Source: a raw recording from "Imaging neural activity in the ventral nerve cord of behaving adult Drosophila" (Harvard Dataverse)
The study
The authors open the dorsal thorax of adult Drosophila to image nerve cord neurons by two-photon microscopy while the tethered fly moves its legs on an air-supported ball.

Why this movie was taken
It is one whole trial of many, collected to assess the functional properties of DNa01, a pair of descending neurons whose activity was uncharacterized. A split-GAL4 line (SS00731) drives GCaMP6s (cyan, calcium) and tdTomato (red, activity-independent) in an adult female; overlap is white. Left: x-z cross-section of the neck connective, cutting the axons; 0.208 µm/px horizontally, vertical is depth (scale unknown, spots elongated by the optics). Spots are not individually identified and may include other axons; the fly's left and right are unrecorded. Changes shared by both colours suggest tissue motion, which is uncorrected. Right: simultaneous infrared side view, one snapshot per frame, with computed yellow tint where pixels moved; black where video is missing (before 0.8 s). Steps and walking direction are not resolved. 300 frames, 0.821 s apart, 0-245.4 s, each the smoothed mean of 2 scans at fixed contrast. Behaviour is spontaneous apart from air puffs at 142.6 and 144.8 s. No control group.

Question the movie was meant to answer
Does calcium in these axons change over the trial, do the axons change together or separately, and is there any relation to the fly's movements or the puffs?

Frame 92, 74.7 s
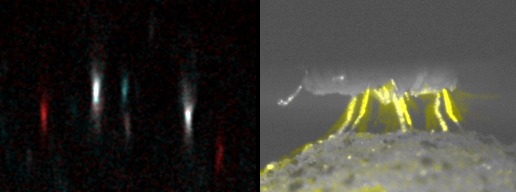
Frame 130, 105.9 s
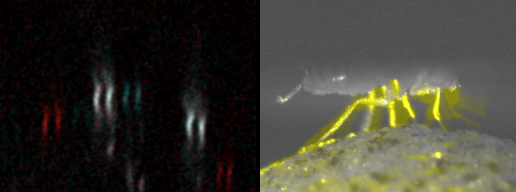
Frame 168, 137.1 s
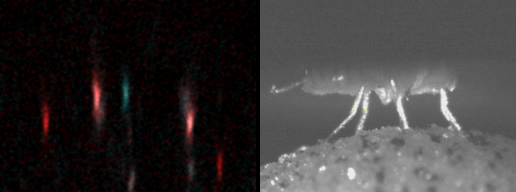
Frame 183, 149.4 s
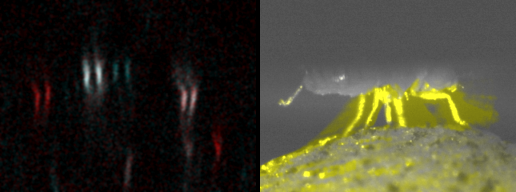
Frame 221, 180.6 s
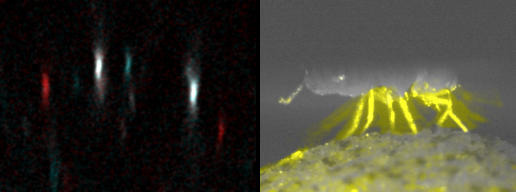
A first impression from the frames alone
The two axons recover calcium seconds apart, and the leader switches from one restart to another. Frames: after restarts at about 58, 91 and 170 s the far axon becomes GCaMP6s-rich while the axon beside the GCaMP6s-rich neighbour stays tdTomato-rich for seconds (62.4, 91.1 and 174.8 s are clear). The order reverses at about 98-101 s and after the puffs at 145-149 s. Tissue motion affects both labels alike, and GCaMP6s kinetics or unequal expression would not swap the leader. Inference: a shared movement-related drive carries a partly independent one for each side, possibly for steering, since other work links DNa01 to turns toward its own side. Here it appears as whole seconds of one-sided silence during active movement.

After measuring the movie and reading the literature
Two steering-neuron axons can wake seconds apart
In all 3 clean restarts of this one trial, calcium in the two presumed axons of a known turning-related neuron pair recovered at different times, the right-hand spot first twice and the left-hand spot once, which fits the pair's published role in turning but was not shown here to accompany turns.

The test that the steering reading most needs did not support it in this movie. Ball rotation could be followed in only 23 slow transitions, and yaw showed no relation to the axon difference (rho -0.02). The method recovers synthetic rotations, but fast movement is out of reach at this frame interval. Two other movies gave nothing either, and one gave a positive relation from 8 transitions.

What is seen is narrower than the first reader wrote. DNa01 is a pair of brain neurons, one per side, whose axons run to the leg centres. In this trial 3 restarts begin with both presumed axons at low calcium. The right-hand spot led at 58.3 and 169.9 s by about 6 s, and the left-hand spot led after the air puffs by 0.8 to 4.9 s, depending on threshold. Red signal, unsaturated pixels, both halves of each axon and a red-only spot argue against motion, focus or saturation. Averaging two scans could shift an onset by about a frame, not by 6 s.

Two examples need correcting. At 98-101 s nothing was recovering: both axons were active and one dipped. At 91 s the leader was already rising. The 'silent' seconds were partly stop-and-go movement: the left-hand axon was low with the other high in 8 of 175 moving frames.

Across four movies from three flies, 9 of 17 clean restarts keep the same leader at every threshold, and 4 keep a lag of at least 2 s. A robust change of leader occurs in this movie and in one other, where lags are one or two frames. An apparent reversal in a third movie failed the threshold check.

The biology is largely in print. The source paper reports that left and right DNa01 activities are poorly correlated and that each accompanies turning toward its own side; later work relates rotation to the right-left difference. The simplest account is therefore that the order of recovery reflects the turn made at the restart. That cause is inferred, as is the identity of the spots. A rival, in which one axon needs sustained walking, is opposed by a single event. What is left as new is a set of restart lags from three events.

One further detail is a single episode: from 86 to 90 s the right-hand axon's calcium climbed while the other fell, in a fly still apart from one brief movement. Steering signals during immobility are known for the related neuron DNa02.

To settle it: use the deposited ball velocities, assign left and right, and ask whether the leading axon at each restart predicts the first turn.

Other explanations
1. Tissue motion, defocus, saturation, or averaging of two scans with smoothing and fixed contrast. Averaging can blur onset by about one 0.8 s frame, so it could produce the 1-2 frame lags of fly3_1351; it cannot produce 6.6 s with steady red and agreement of unsaturated pixels and axon halves. About 3% for the main movie's long lags.
2. Unequal expression or indicator kinetics: could bias threshold crossing (some lags elsewhere do flip with threshold), but lead sign here is stable and reversed at 145 s. About 4%.
3. The axons follow different aspects of movement (A sustained walking, B any leg movement) rather than turning. For: A rises near the return of sustained movement at about 64 and 175 s, and the yaw test was negative. Against: A leads at 145 s, one event only. About 16%.
4. One bright spot is not DNa01. Spots are unidentified and other spots are labelled; against: similar brightness, shared decay in long pauses, similar wide pair in other flies. About 7%.
Calcium at floor does not prove absence of spikes.

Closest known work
PMC6197219 (source, passages read): nearest. Same line, indicator and preparation; independent left and right activity, same-side turning. Left over: lags and leader at restarts from rest, here n = 3.
PMC12279373 (opened, passages): electrophysiology of DNa01 and DNa02; rotational velocity relates to right-left difference; DNa02 keeps lateralised odour responses in immobility. Differs: spikes, no left-right restart order seen.
PMC12778575 (opened, passages): calcium imaging with the same DNa01 hemidrivers; right-left difference correlates with rotational velocity. Differs: filters, not restarts.
PMC9605690 (opened, passages): population descending recordings, walking and turn encoding. Differs: many cells.

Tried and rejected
Turning from ball snapshots: first version failed on the second movie through a diverged outline fit; redone with fixed geometry and synthetic controls. It is valid for slow rotation but covers at most 23 moving transitions against 175 active frames, and it did not support steering in 3 of 4 movies.
Saturation, depth shift and bleed-through as causes: rejected.
98-101 s as a restart with reversed order: rejected.
Leader reversal in fly4_1526, claimed on one threshold: withdrawn after the threshold sweep. The 8-to-2 split in fly3_1351: reduced to 3 left and 1 right robust restarts.
Restarts at 174.9 and 210.2 s: dropped, at least one axon was already up.

